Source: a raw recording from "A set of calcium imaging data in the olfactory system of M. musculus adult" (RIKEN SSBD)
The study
In vivo two-photon GCaMP imaging of sensory neuron cell bodies, their axon terminals in olfactory bulb glomeruli, and mitral/tufted cells, comparing activity during nasal airflow (natural breathing, artificial sniffing or continuous flow) and during odors at several dilutions.

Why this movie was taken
It is one odor trial of many, phenethylamine 1:1000 (dilution inferred from the file name), in a living tracheotomized mouse with artificial sniffing, one cycle per 0.6 s (inferred). GCaMP3 (brighter when calcium rises) is in mitral/tufted cells, here probably their dendrites in glomeruli (inferred). Both panels show the same 509 x 509 µm field, 1.99 µm per pixel. Left: fluorescence in gray. Right: dF/F against the mean of 48-53 s; black no change, red to yellow to white increases (+30, +80, +150% or more), blue to cyan decreases (-25, -50%). 88 frames, 0.429 s apart, 3-frame running mean, cover 39.9-77.3 s of an 81 s recording. Stimulus times are not recorded; onset near 55 s is inferred from signal timing in sampled trials of the series. No motion or bleaching correction; detector offset not subtracted. Sniffs are not resolved; fast flicker or banding may be aliasing.

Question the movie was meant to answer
Does fluorescence change around the inferred odor time, and if so where, in which direction and for how long?

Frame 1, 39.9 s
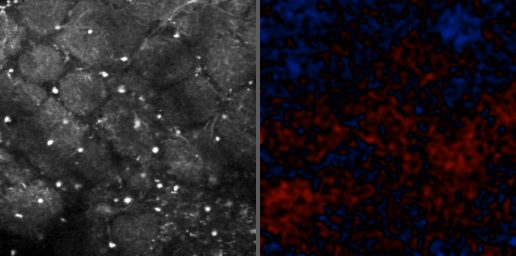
Mitral and tufted cells, the output neurons of the olfactory bulb, are filmed here probably through their apical dendrites, whose tufts fill glomeruli: the roundish, faintly textured domains roughly 80 to 120 µm across, separated by darker borders where periglomerular cells normally sit. In the mouse, sensory neurons expressing one odorant receptor converge on a few glomeruli and release glutamate onto these tufts, while local interneurons inhibit both sides of the synapse. Depolarization and glutamate receptors admit calcium, which GCaMP3 reports. The compact bright spots between and over glomeruli could be cell bodies, processes cut end-on or autofluorescent material; brightness alone does not mean they are active.

The experiment will ask which glomeruli phenethylamine recruits or suppresses. As an amine it is known to activate trace amine-associated receptors, whose glomeruli cluster in the dorsal bulb, but whether any lie in this field is unknown. Airflow matters too, because many sensory neurons respond to mechanical pressure, so artificial sniffing can itself drive the bulb.

About 15 s before the inferred odor, the dendrites are near baseline: dF/F is weak and mottled, with a few glomerulus-sized patches slightly above or below the later reference. These probably reflect ongoing sniff-related or spontaneous activity, though slow focus drift could contribute.

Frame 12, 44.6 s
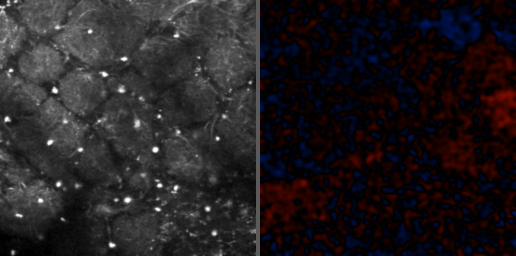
The mitral and tufted cells are still in their pre-odor state, but individual glomeruli fluctuate on their own schedules. The clearest is a glomerulus cut by the field's lateral edge, on the side away from the two brightest-rimmed round glomeruli: its dendrites are near reference at 40.8 s, modestly raised by 41.6 s, strongest around 43.8 s and still raised now, with a fairly sharp border. The glomerulus at the lower opposite corner waxes and wanes, while one near the top edge returns toward reference and then dips again.

Sister cells in one glomerulus share sensory input and, in other work, are coupled by gap junctions and glutamate spillover, so their tufts would tend to rise together. The edge glomerulus's roughly 3 s elevation outlasts single sniffs, suggesting a slow spontaneous or airflow-driven change, although aliasing may shape the faster flicker. Because the anatomy stays in place and patches change independently, uniform focus drift now looks less likely as the main cause. None of this can be assigned to phenethylamine.

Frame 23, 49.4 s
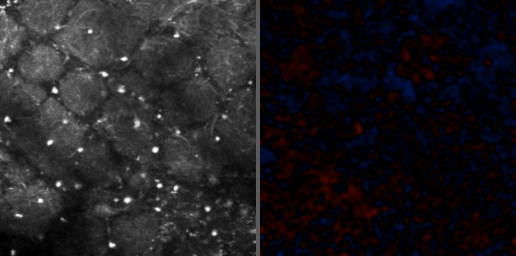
The edge glomerulus ends its spontaneous episode, and the mitral/tufted dendrites settle into a quieter pre-odor state. Its tufts stay raised through 45.5 s, when weaker elevation also extends over neighboring glomeruli, then return close to reference by 46.3 s and do not regain that level. A fall within about a second, already smoothed by the running mean, is fast enough for calcium extrusion and GCaMP3 unbinding once excitation wanes. Whether sensory drive dropped or periglomerular inhibition curtailed it cannot be told here.

The lower-corner glomerulus instead alternates between slightly raised and near or below reference, as at 47.6 and 48.5 s. Repeated sniff-driven input sampled out of step could produce this, so its apparent rhythm is not reliable.

Part of the quiet after 48 s is built in, because these frames help define the reference; the edge glomerulus's decline came before that. By 49.4 s only weak, scattered deviations remain, giving a fairly stable baseline for judging the odor response.

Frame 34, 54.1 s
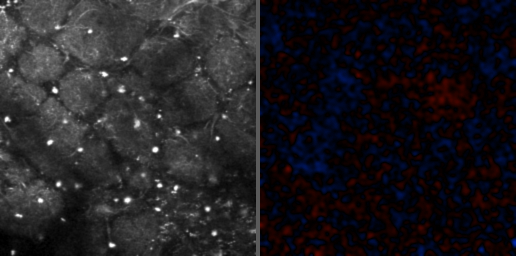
The mitral/tufted dendrites remain in their pre-odor state, with weak, brief fluctuations and no sustained response. Some still follow glomerular outlines: the tufts near the top edge are slightly raised at 50.2 s and below reference at 51.9 s, while a round glomerulus just below them does the opposite. Such opposed changes fit separate sensory inputs, each with its own timing relative to the sniff, but neither swing lasts.

At 53.2 s a weak rise instead crosses several glomeruli as a horizontal band. Sister-cell coupling would not cross those borders this way; sniff-driven activity caught by the line-by-line scan, or slight tissue movement, is more likely.

By 54.1 s the rise is concentrated in one dim glomerulus bordering the earlier edge glomerulus. At about 4% it is no stronger than the preceding flicker, so whether it is the first odor-driven excitation depends on whether it persists and grows.

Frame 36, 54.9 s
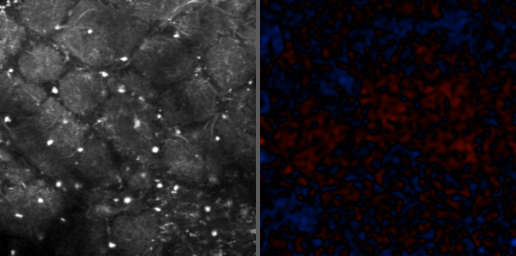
Mitral/tufted dendrites now rise weakly across several glomeruli at about the time odor is expected, but this is not yet a clear odor response. The dim glomerulus flagged earlier stays slightly raised through 54.5 s. By 54.9 s its central neighbor has joined it, along with tufts toward the opposite lateral edge that were below reference at 54.1 s.

Odor arriving with a sniff could recruit several glomeruli together. However, the rise again runs as a broad band across glomerular borders, like the one at 53.2 s, so sniff-driven activity sampled out of step, or slight tissue movement, explains it as well. Because the running mean makes neighboring frames share data, the dim glomerulus's persistence is weak evidence.

The lower-corner glomerulus falls below reference over the same interval. Lateral inhibition could do this, but the dip resembles its earlier swings. A real response should grow and settle within glomerular outlines.

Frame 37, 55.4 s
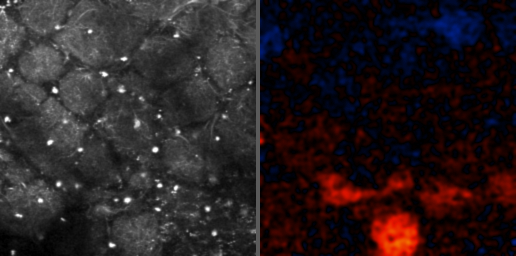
Mitral/tufted dendrites now give their first strong, glomerulus-bound response, at the expected odor time. In the round glomerulus at the lower edge, tufts go from reference to roughly 35% above it, locally about 45%, within one frame, filling its outline, and its anatomy visibly brightens too. Weaker rises light the small glomerulus just above it and several patches on either side. Phenethylamine has probably reached sensory neurons feeding these glomeruli, whose glutamate release depolarizes the tufts and admits calcium. The size, speed and fit to glomerular borders argue against tissue movement. The running mean dilutes this first response, so the true rise is probably larger.

The broad central rise at 54.9 s has mostly faded, so it was probably not the odor response. A glomerulus near the top edge dips further, perhaps through lateral inhibition, but its dip began earlier and resembles previous swings. If odor arrived partway through the scan, silence higher in the field may only reflect earlier sampling.

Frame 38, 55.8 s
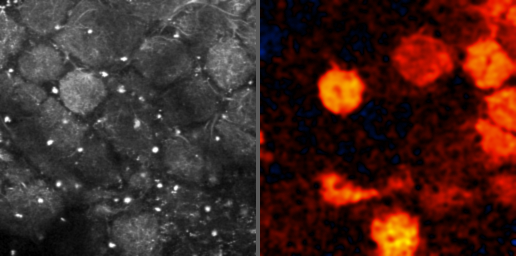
Mitral/tufted dendrites now respond in a sparse set of separate glomeruli, the pattern expected when an odor recruits particular receptor channels. Within one frame, the tufts of a round glomerulus in the upper half rise from near reference to roughly 55-60% above it, while its equally round neighbor stays almost silent. Several glomeruli along the lateral edge rise to about 40-50%, and a dimmer one beside them rises less. The lower-edge glomerulus climbs further, to about 65% and locally near 75%.

Sharp borders between active and silent neighbors suggest that each glomerulus follows its own sensory input, with little excitation spilling across. Different amplitudes probably reflect receptor sensitivity, inhibition or timing, but the running mean still blunts them.

The upper responses following the lower ones by one frame supports odor arrival partway through a scan, so this need not be neural spread. All the weak lower patches that lit at 55.4 s are now brighter, so they belong to the response. The upper dip has vanished, which weakens the lateral-inhibition explanation.

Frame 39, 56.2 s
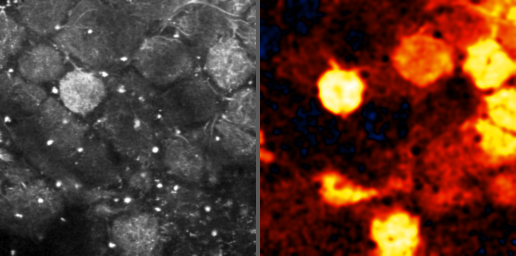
The same sparse set of mitral/tufted dendrites is now driven harder, with no clear new strongly active glomerulus. Tufts in the upper round glomerulus reach roughly 125% above reference, those along the lateral edge about 80-100%, and their dimmer neighbor about 45%. Continued receptor input probably sustains glutamate release while calcium accumulates and binds GCaMP3, but the running mean would also stretch an abrupt rise over these frames. The lower-edge glomerulus, which started first, reaches about 110%, gaining as much in this frame as the edge group but less than the upper one.

A short process at the upper round glomerulus's margin rises too, possibly a dendrite of a responding cell. Weaker elevation surrounds the edge glomeruli; spillover, weak recruitment or out-of-focus fluorescence could explain it. The round neighbor rises only slightly, and the few patches below reference resemble earlier flicker, so suppression is not established.

Several compact bright spots stay near reference amid rising tissue, favoring autofluorescence over responding cell bodies, unless they are saturated.

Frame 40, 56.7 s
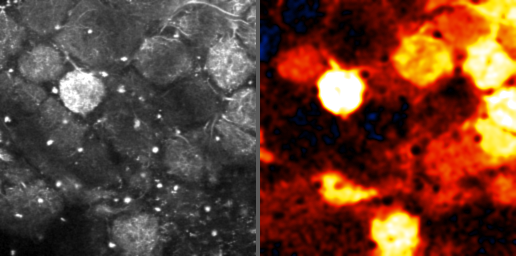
The mitral/tufted response now differs in timing between glomeruli: the dendrites' first steep rise is ending in some while another glomerulus is only now being recruited. The tufts of the strongest upper glomerulus pass about 150% above reference, where the map saturates, and the process at its margin rises with them, supporting a dendrite of a responding cell. The edge tufts reach roughly 100-130% and the dimmer glomerulus beside them about 65%. The lower-edge glomerulus, the earliest responder, still gains but more slowly, to about 125%, perhaps as inhibition or adaptation begins to balance its sensory drive.

The round neighbor, at most 10% above reference until now, rises to about 30% across its whole outline, so it is a late, weaker responder rather than a nonresponder. Its receptors may need odor to accumulate over another sniff, or inhibition may have delayed its tufts. Spillover or scattered light from the strong glomerulus seems less likely, because tissue on that glomerulus's opposite side stays near or slightly below reference.

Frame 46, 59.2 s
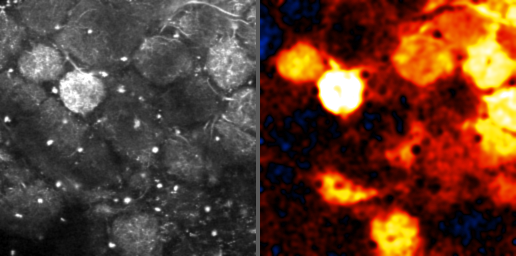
The mitral/tufted glomeruli now diverge: one is still being recruited while others relax. Tufts of the late round neighbor climb to roughly 75% above reference and level off around 58.4 s. Meanwhile the dimmer glomerulus beside the lateral edge falls to about 50%, and the lower-edge glomerulus loses a third of its peak, from nearly 130% to about 80-85%. The edge group eases only slightly and the strongest glomerulus stays beyond the map's ceiling, although its raw fluorescence has begun to fall.

Opposite slow trends are hard to explain by focus drift or one shared change in drive. The late riser's receptors may need odor to build up over several sniffs, whereas receptor adaptation or GABAergic feedback onto sensory terminals may trim the decliners. The neighbor's climb while the strong glomerulus does not brighten further weakens scattered light as its cause.

A small central patch, faint at 56.7 s, also keeps rising, to nearly 40%, so it too is a slow responder. Slight dips in silent tissue recur, including beside the lower-edge glomerulus, and could be lateral inhibition, but they remain shallow and patchy.

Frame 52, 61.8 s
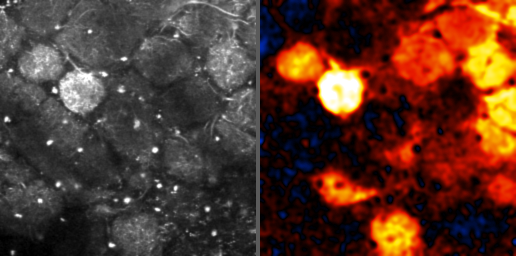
The mitral/tufted dendrites remain driven in the same set of glomeruli, but most responses now sag slowly, as expected if odor input continues while its effect is trimmed. The dimmer glomerulus beside the lateral edge falls from about 50% to 37% above reference, and the edge group and lower-edge glomerulus each lose about a fifth. The late round neighbor slips only from about 75% to 65%. The strongest stays near map saturation, but its falling raw fluorescence shows that it is declining too.

The spontaneous episode before odor collapsed within about a second, so calcium clearance and GCaMP3 unbinding alone should not take this long; odor removal is therefore unlikely yet. Receptor adaptation or GABAergic feedback onto sensory terminals could reduce glutamate release, to different degrees in each channel. In other work, habituation to a 30 s odor spared responses to direct nerve stimulation, pointing to the periphery (PMC4585128).

The diffuse elevation beside the edge group weakens with flicker. One small domain at the opposite lateral edge has sunk to roughly 6-9% below reference, for longer than its pre-odor swings, and could be laterally inhibited. Other silent tissue barely changes, so inhibition remains unproven.

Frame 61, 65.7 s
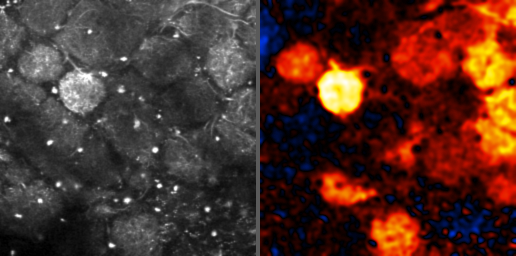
The mitral/tufted dendrites stay excited about 10 s after the response began, but their calcium signal keeps sinking in the same glomeruli, with no new recruitment. The strongest glomerulus's tufts have now mostly come off the map's ceiling, to about 120% above reference, so their decline is visible on the map as well as in raw fluorescence. The late round neighbor loses about a third, from about 65% to 40-45%. The lower-edge glomerulus slips to about 50% and the dimmer glomerulus to about 26%, each losing over a quarter; the edge group, now about 60-70%, loses somewhat less.

Most silent tissue flickers around its earlier level without a matching downward trend, which weakens drift or bleaching as the main cause. The exception is the small domain at the opposite lateral edge, still about 10% below reference. Receptor adaptation or presynaptic inhibition, differing by channel, fits better. The late neighbor's fall means any odor build-up that recruited it no longer sustains it. No abrupt, shared collapse marks odor removal yet, although a gradual washout cannot be excluded.

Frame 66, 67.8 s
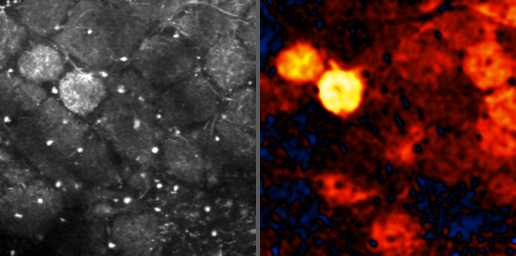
The mitral/tufted glomeruli now split abruptly, probably because odor delivery has ended. The edge group and lower-edge glomerulus keep their slow course through 67.4 s; by 67.8 s the lateral-edge tufts have dropped from about 55-65% to 30-40% above reference, the lower-edge glomerulus from about 40% to 27%, and the dimmer one from about 23% to 17%. This nearly synchronous decline, far faster than the preceding sag, suggests a shared loss of receptor drive, with calcium extrusion and GCaMP3 unbinding following.

The late round neighbor does the opposite, climbing from about 40% at 66.5 s to 67% across its outline while its raw fluorescence brightens, so this is not a focus or bleaching effect. Part of the climb comes before the collapse, within its usual flicker, and only the last step is unusually large. Release from inhibition could produce such an off-response, but two repeat trials of this field show no comparable rise there as the others collapse. A chance fluctuation, sniff timing or a pressure change at valve switching is at least as likely.

The strongest glomerulus barely changes, perhaps because its receptors still respond to residual odor. Whether the decline continues will test the offset interpretation.

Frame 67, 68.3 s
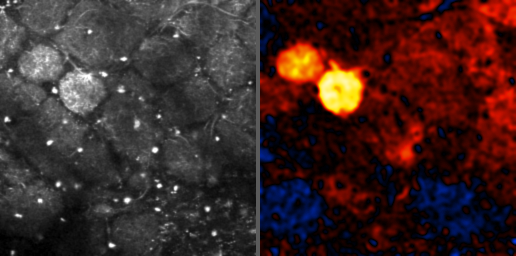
The lateral- and lower-edge mitral/tufted glomeruli are switching off, which strengthens the odor-offset interpretation. Lower-edge tufts fall from about 27% above reference to near reference in one frame, the lateral-edge group drops to about 15-20%, and its dimmer neighbor, about 15%, nearly merges with surrounding tissue. Once receptor drive stops, calcium extrusion and GCaMP3 unbinding can clear the signal this fast, as in the pre-odor episode, with the running mean still blurring the exact rate.

The strongest glomerulus and its late round neighbor lose only a little, and the small central patch persists near 30%. Their receptors may still bind residual odor, or their tufts may keep firing. The neighbor's brief rise has stopped.

The lower-corner glomerulus, about 6% below reference, and the tissue beside the lower-edge glomerulus now dip more uniformly. The corner dip is deeper than any of its pre-odor swings and recurs at the same moment in two repeat trials, so lingering inhibition or altered airflow drive at offset is plausible, though small.

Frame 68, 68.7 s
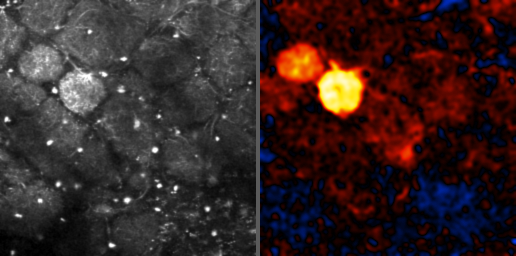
The lateral-edge mitral/tufted dendrites have now lost their odor response: from about 15-20% above reference, their tufts return to near reference in one frame, with small patches slightly below it. About a second separates their first sharp drop from baseline, matching the pre-odor collapse and fitting calcium clearance after receptor drive ends. The shallow undershoot is too patchy to show inhibition.

As they fall, other tufts rise weakly. The dark glomerulus between the edge group and the dimmer neighbor, hardly driven during odor, reaches about 12%, and a glomerulus at the top edge near the late round neighbor, silent until now, reaches about 8%. Both rises recur at this moment in two repeat trials, so they are credible small off-responses, through release from inhibition or a change in airflow. Mitral cells occasionally show off-responses in other work (PMC4219419).

The strongest glomerulus, by contrast, stays at roughly 110%, and the central patch also persists. Clearance is fast elsewhere in the same tissue, so slow GCaMP3 unbinding cannot easily explain this; these tufts are probably still being excited, by residual odor at sensitive receptors or by persistent firing. The late round neighbor slips to about 50%. The lower-corner dip eases, while the dip beside the lower-edge glomerulus persists.

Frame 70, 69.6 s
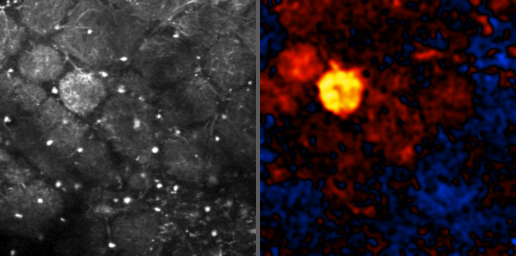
The two glomeruli that outlasted the others are now losing calcium as well, but more slowly than the edge group did. Tufts of the strongest slip to about 78% above reference, and its margin process stays raised with them. The late round neighbor falls steadily from about 50% to 27%, and the central patch fades. The edge tufts cleared from about 60% in little more than a second, so the strongest probably still receives waning excitation, from residual odor or continued firing.

The lateral-edge tufts, meanwhile, keep going down, and the patchy undershoot becomes a coherent domain roughly 5% below reference. It stops sharply at the dark glomerulus that was hardly driven during odor, which stays about 10% raised, and this argues against uniform focus drift. A real post-odor undershoot is therefore likely: lingering inhibition, afterhyperpolarization or adapted receptors could suppress ongoing sniff-driven activity. The top-edge glomerulus that rose at offset also stays about 10% raised. The dip beside the lower-edge glomerulus widens, though that tissue is dim and noisy.

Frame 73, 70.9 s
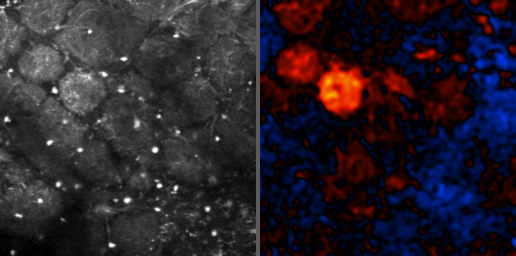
The mitral/tufted tufts of the strongest glomerulus are now shutting down steadily, as their remaining excitation wanes. They drop frame by frame from about 78% to 43% above reference, and the margin process fades with them. This is still slower than clearance in the edge tufts, so weak input from residual odor or declining firing probably continues.

The late round neighbor, already low, slips from about 27% to 20% with a brief pause too small to separate from its flicker. It and the strongest glomerulus have now both lost more than half their late-odor signal, so their shared slow decline may reflect residual odor at both sets of receptors.

The lateral-edge undershoot persists and deepens to about 10% in places, still sparing the dark, slightly raised glomerulus beside it, which supports a real post-odor dip. The small glomerulus just above the lower-edge one, back at reference a second ago, rises anew to about 10%; whether this is renewed excitation or slight tissue movement is unclear. Weak elevation elsewhere recedes, and some central tissue slips below reference, but these shifts are no larger than earlier flicker.

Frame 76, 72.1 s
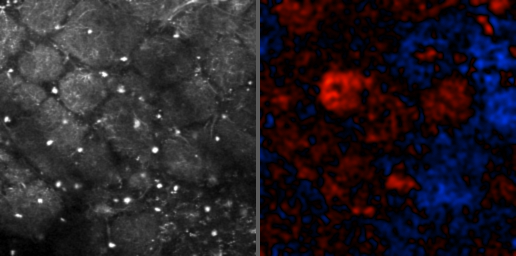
The strongest glomerulus is losing the last of its odor-evoked calcium, and its late round neighbor has returned to rest. Mitral/tufted tufts in the strongest glomerulus fall from about 43% to 19% above reference, more gently with each step, as expected when extrusion and GCaMP3 unbinding outpace a fading input. The margin process is almost back to reference. The neighbor drops from about 20% to near reference by 72.1 s.

The dark glomerulus between the edge group and the dimmer neighbor stays raised by about 10% and fills its outline more uniformly, while the adjoining undershoot persists. Their opposite signs across a shared border again favor local circuit or receptor effects over drift. This glomerulus was hardly excited during odor, so a small off-response or resumed sniff-driven activity could explain its rise.

The dimmer neighbor itself is back at reference. The small glomerulus above the lower-edge one climbs to nearly 20% within a compact outline; because it had first returned to reference, this is a second rise rather than a prolonged odor response. The weak, diffuse rise in previously dipped tissue opposite the lateral edge is no larger than pre-odor flicker.

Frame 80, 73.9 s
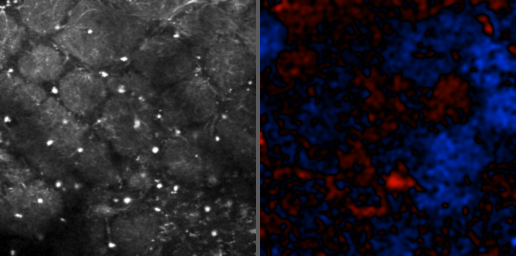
The strongest glomerulus has finished its odor response: its mitral/tufted tufts fall from about 19% above reference to about 5% by 73.0 s and sit at or slightly below reference from 73.4 s, while the margin process fades too. Its excitation therefore outlasted that of the edge group by roughly five seconds, which still fits residual odor or prolonged firing.

The lateral-edge undershoot persists, and a second domain, a weakly driven glomerulus between that edge and the lower-edge glomerulus, deepens to about 12% below reference. The dark glomerulus beside the edge group stays faintly raised, while the dimmer odor-responding neighbor slips slightly below reference. The small glomerulus just above the lower-edge one reaches about 20-25%, so bleaching or uniform drift cannot explain the pattern alone. Lingering inhibition or reduced sniff-driven input is plausible for the dips. The small glomerulus's second rise could be delayed excitation or local tissue movement.

A weak central rise at 73.0 s fades within a second, and the late round neighbor's slight lift is no larger than earlier flicker; neither counts as a renewed response.

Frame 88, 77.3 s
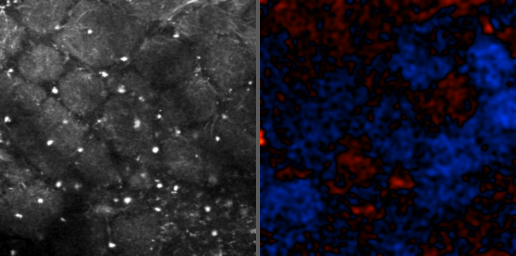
The mitral/tufted dendrites have left the odor response, and glomeruli again fluctuate separately, though some have not regained their pre-odor level. The lateral-edge tufts are now about 8-14% below reference, roughly 8 s after their undershoot became coherent. That is long for ordinary afterhyperpolarization, so adapted receptors, lingering inhibition or weaker airflow drive seem more likely; a dip of similar depth in the same glomeruli in two repeat trials makes a chance tissue shift unlikely. The dimmer neighbor is also about 6% below, while the dark glomerulus between them is near reference to slightly raised. The second domain recovers little.

The top-edge glomerulus near the late round neighbor, raised since odor offset, still fluctuates at about 4-9% above reference. It never rose this far before odor, so this is more likely a lasting offset effect than resumed flicker. The lower-corner glomerulus drops to about 8% below reference within one frame at 77.3 s, filling its outline and dimming in the raw image. That exceeds its pre-odor dips, but a single frame cannot separate sampled sniff activity from a real change.

The small glomerulus above the lower-edge one stays raised near 20%, slightly less by the end. Delayed excitation or slight displacement could cause this. No return of the odor-evoked map follows.

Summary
Sensory neurons sharing a receptor excite mitral/tufted dendrites within particular glomeruli, while local inhibition shapes the response; GCaMP3 reports the resulting calcium. Before odor, glomeruli fluctuated weakly and separately, one staying raised by about 10% for roughly 4 s (41.6-45.5 s). At 55.4 s the lower-edge tufts rose abruptly, and by 55.8 s a sparse set had joined, including one round upper glomerulus and the lateral-edge group. The upper one passed 150% by 56.7 s; its round neighbor rose late, to about 75% by 58.4 s. Most responses then sagged unequally, probably through receptor adaptation or presynaptic inhibition. At 67.8 s the edge glomeruli dropped sharply, probably at odor offset, while the late neighbor rose briefly. The edge tufts reached baseline by 68.7 s, as a dark glomerulus beside them and one at the top edge rose weakly; the strongest glomerulus took until about 73.4 s. At 77.3 s several former responders lay below reference, including the lateral-edge group and, more weakly, its dimmer neighbor. The glomerulus between them, weakly driven at most during odor, was near reference to slightly raised.

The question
Yes: fluorescence rises strongly near the inferred odor time, in sparse glomeruli with sharp borders. The movie answers clearly for increases: 55.4-56.7 s shows onset, 61.8 s the sustained map, and 67.8-68.7 s the shutdown. Most responders stay raised for about 12-13 s, and the strongest for about 18 s. Two repeat trials give the same map, onset within a frame and the same shutdown time. Decreases are answered only partly: during odor, one small domain at the opposite lateral edge sinks by about 10%, little more than pre-odor flicker, whereas the lateral-edge undershoot from 69.6 s is coherent, reaches about 8-14% and is unfinished at 77.3 s. Attribution to phenethylamine remains inferential, because stimulus times are missing and there is no air-only control. Sniff locking cannot be judged.

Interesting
1. As the edge tufts fall at offset, the dark glomerulus between responders rises to about 12% and a top-edge glomerulus to about 10%. Both rises recur in two repeat trials, the first reaching about 18% and 36%, so they are better off-response candidates than the late neighbor's rise at 67.8 s, which does not recur. Release from lateral inhibition or valve pressure could cause them. Blank valve switches, GABA-receptor block and simultaneous imaging of sensory terminals would separate these.

2. The strongest glomerulus outlasts the edge group by about five seconds, and for longer in the repeats. Sensitive receptors may detect residual odor, or its tufts may keep firing. Fast clearance elsewhere makes slow GCaMP3 unbinding unlikely; I favor residual odor moderately. Measuring odor with a photoionization detector, varying dilution and imaging terminals would test it.

3. The edge undershoot falls on former responders, spares the dark glomerulus between them and recurs in both repeats at similar depth. Adapted receptors could weaken sniff-driven activity, or inhibition could linger. I am fairly confident that it is real, although a reproducible local tissue shift after odor is not excluded. Stopping the artificial sniff, a calcium-insensitive reference dye and longer recordings would test it.

